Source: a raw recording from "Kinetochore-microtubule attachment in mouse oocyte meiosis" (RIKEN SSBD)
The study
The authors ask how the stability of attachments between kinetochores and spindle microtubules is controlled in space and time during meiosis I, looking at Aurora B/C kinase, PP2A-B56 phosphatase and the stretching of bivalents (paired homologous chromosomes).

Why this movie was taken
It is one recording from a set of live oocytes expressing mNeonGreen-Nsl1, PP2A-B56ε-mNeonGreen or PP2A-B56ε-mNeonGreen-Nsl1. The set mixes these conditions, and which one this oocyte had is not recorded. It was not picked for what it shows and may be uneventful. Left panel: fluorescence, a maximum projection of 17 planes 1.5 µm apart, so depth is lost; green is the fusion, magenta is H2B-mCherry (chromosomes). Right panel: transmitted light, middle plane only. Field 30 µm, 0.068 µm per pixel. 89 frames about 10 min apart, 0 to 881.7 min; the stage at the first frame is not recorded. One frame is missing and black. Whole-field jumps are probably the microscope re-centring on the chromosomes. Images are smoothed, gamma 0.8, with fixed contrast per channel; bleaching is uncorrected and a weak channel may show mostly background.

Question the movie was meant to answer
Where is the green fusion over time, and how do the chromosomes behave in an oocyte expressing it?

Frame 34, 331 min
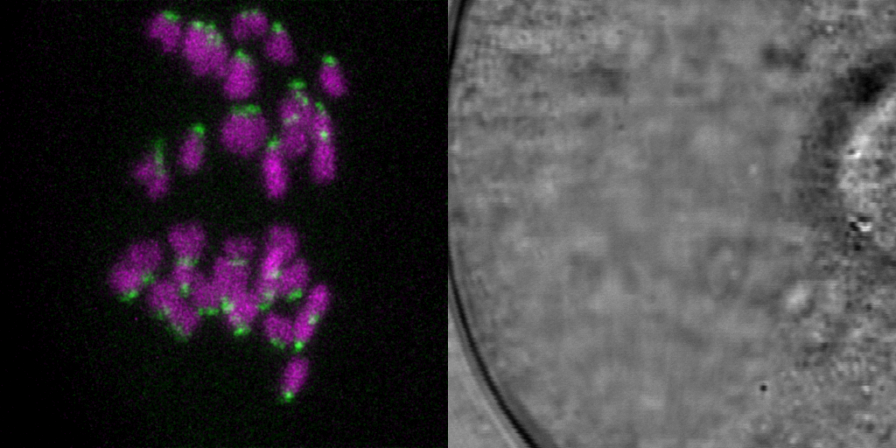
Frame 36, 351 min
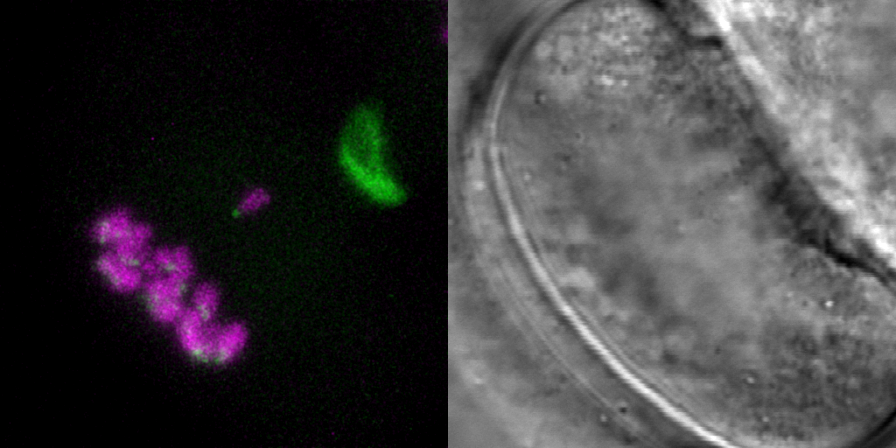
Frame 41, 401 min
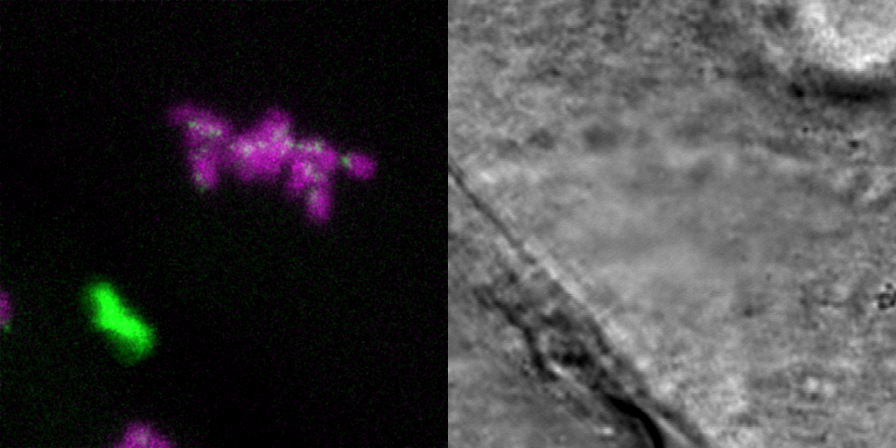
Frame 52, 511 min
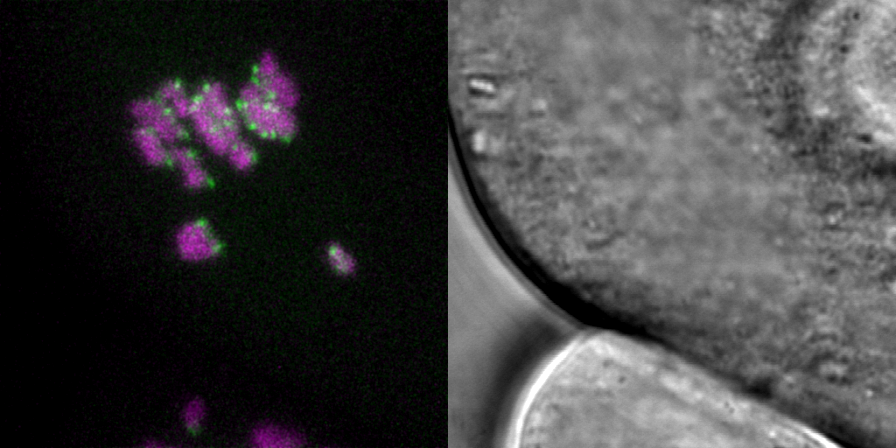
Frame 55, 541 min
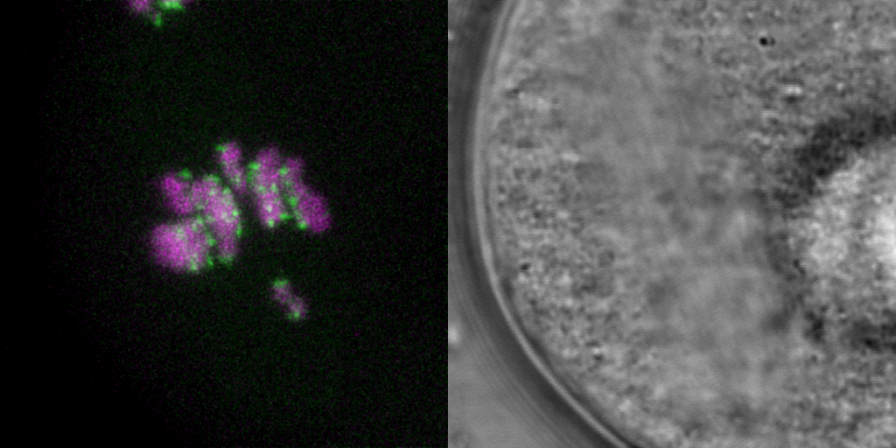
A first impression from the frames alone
The fusion leaves kinetochores relatively depleted and concentrates in the midzone and midbody for about 150 min. Seen: patches between the sets at 341 min become a bright crescent at 351 min and a compact rod by 401 min, then dim and broaden by 471-491 min. Kinetochore foci dim at 351-371 min and sharpen again by 401 min. Known: in somatic cells PP2A-B56 acts with KIF4A at the central spindle; a Mis12-complex subunit alone would not be expected to relocate this way. Inference: the fusion contains B56, and its partners switch reversibly as CDK1 activity falls and then rises. A kinetochore-tethered fusion moving to the midzone would mean the tether does not dominate at anaphase.

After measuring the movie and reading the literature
Kinetochore-marking fusion gathers between chromosomes as egg divides
As a mouse egg cell pushes off its first polar body, the green fusion fades at kinetochores and builds up between the two chromosome sets for over two hours, as it does in two of three other oocytes, which is most simply explained if it carries the phosphatase subunit B56.

What cannot be settled comes first. The construct in this oocyte is unrecorded, and neither a B56 mutant nor depletion of KIF4A or PRC1 is available here. Location and timing are seen; identity is inferred; mechanism is untested.

When the homologues separate, the green fusion appears in a new place. At 331 min it is seen only at kinetochores. Ten minutes later patches lie across the middle of the spindle; by 351 min they form a crescent, and by 401 min a body about 2.4 by 5.5 um at the egg/polar-body boundary. It dims, barely broadens, and leaves the field around 500 min. Maximum projection flattens its depth, and saturation clips its peak. Neither could create it: the chromosomes carry almost none of this pattern, and the same processing shows none in L2.

The sequence occurs in 3 of 4 oocytes: this one, L10 and L25. On one measure they give 216-469k units, against at most 13k in L2. L2's best evidence is a single frame with both sets at the edges and the middle in view, backed by later frames.

Kinetochores lose fusion as the midzone gains it. Focus contrast is misleading, because crowded chromosomes lower it in L2 as well. The brightest chromosomal green falls in all three positive oocytes, and apart from one frame does not in L2. This favours the first reader's description, though crowding could lift L2's values. Whether the lost kinetochore material supplies the midbody is open. The midbody holds 1.2 to 2.6 times the summed kinetochore signal here, depending on the mask, but on the disc measure less in L25. Spare, unanchored fusion is a likely contributor, and then the tether is bypassed rather than overruled. Cleaved fusion is not excluded.

That the fusion contains B56 is the simplest reading, about 85%. L10's faint, slowly rising foci fit B56e alone. The strong foci of main and L25 fit the tethered fusion, but main's resemble L2's before anaphase, so calling L2 Nsl1-alone leans on its missing midzone and late anaphase, and is partly circular.

Much of this is expected. The nearest paper opened shows B56 in the central spindle of worm oocytes at anaphase I (PMC7787666). KIF4A binds B56 (PMC7108865), a review describes redirection from BubR1 to KIF4A (PMC12357305), and Kif4a and Prc1 occupy the mouse oocyte midbody or midzone. What is left is the mouse oocyte, a probable kinetochore tether, and persistence for at least about 150 min. The source paper's text and Figure S5E could not be read.

Next: obtain the construct labels, test a B56e mutant unable to bind LxxIxE motifs, and quantify all pools in 3D at one-minute intervals.

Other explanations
1) Nsl1/Mis12 complex itself goes to the midzone. For: Prc1 binds the Ndc80 complex at mouse oocyte kinetochores (PMC7253481); main and L2 have similar kinetochores. Against: L2 has no midzone, if L2 is Nsl1 alone, which is unrecorded. About 10%.
2) Fusion cleaved to free B56e-mNeonGreen, or B56e alone at high expression. For: L10 shows a strong midbody with weak foci. Against: main has strong foci from early on and again in meiosis II. About 20% together; both still contain B56.
3) Autofluorescence, trapped cytoplasm or nonspecific aggregate. Against: absent in L2, begins as patches at the equator, little red. About 3%.
4) Kinetochore pool moves bodily to the midzone. For: kinetochore green falls while the midzone rises, in 3 of 3 positive oocytes. Against: midbody is 1.2-2.0 times (disc) or 1.9-2.6 times (mask) the summed metaphase foci (180-190k); the lower value leaves little margin, and L25's disc value (216k) is below its foci sum (about 340k). Partial transfer stays possible; as the only source, about 15%.
5) Saturation, bleaching and focus distort peak size and decline, not presence.

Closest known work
PMC7787666 (passages opened), nearest: in C. elegans oocyte meiosis I, GFP-tagged B56 subunits PPTR-1 and PPTR-2 and scaffold PAA-1 concentrate in the central spindle at anaphase I, through the BUB-1 LxxIxE motif. Same: B56 at the central spindle of an oocyte's first division. Differs: worm, no artificial tether, PAA-1 gone by late anaphase. Left as new: mouse oocyte, a probable Nsl1 tether, and persistence as a midbody for at least about 150 min.
PMC12357305 (passages opened): review suggesting KIF4A redirects PP2A-B56 to the central spindle in anaphase once BubR1 is gone; this is the reader's mechanism.
PMC7108865 (passages opened): KIF4A binds B56 through LxxIxE and a basic patch; cites Bastos, Cundell and Barr 2014 for the anaphase central spindle (not opened).
PMC6065292 (passages opened): Kif4a at the midbody in mouse oocyte anaphase-telophase I; no phosphatase.
PMC7253481 (passages opened): Prc1 at the midzone in mouse oocyte anaphase I and at kinetochores through Ndc80; no B56.
PMC7072534 (passages opened): mouse oocyte PP2A-B56 review; searched passages gave no B56 midzone report.
PMC6398977 (passages opened): B56 isoforms at centromere and kinetochore in HeLa; no midzone passage found.

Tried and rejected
My first draft said the kinetochore dip is not diagnostic because L2 dips too; a per-set percentile went against that, so it was withdrawn. The draft also said kinetochores alone sort the oocytes into three classes; main and L2 overlap, so that was withdrawn. Pre-anaphase off-chromosome sums (100-170k; 57-105k) include kinetochore foci at bivalent tips and are not midzone. Midbody tracking jumped to chromosomes at 481-491 min; those rows were dropped. Absolute intensity was not compared between movies because display scaling differs. In L2, the best-disc position may include haze or edge brightness, so 5-13k is an upper limit. Searches found no mouse oocyte report of B56 at the midzone.

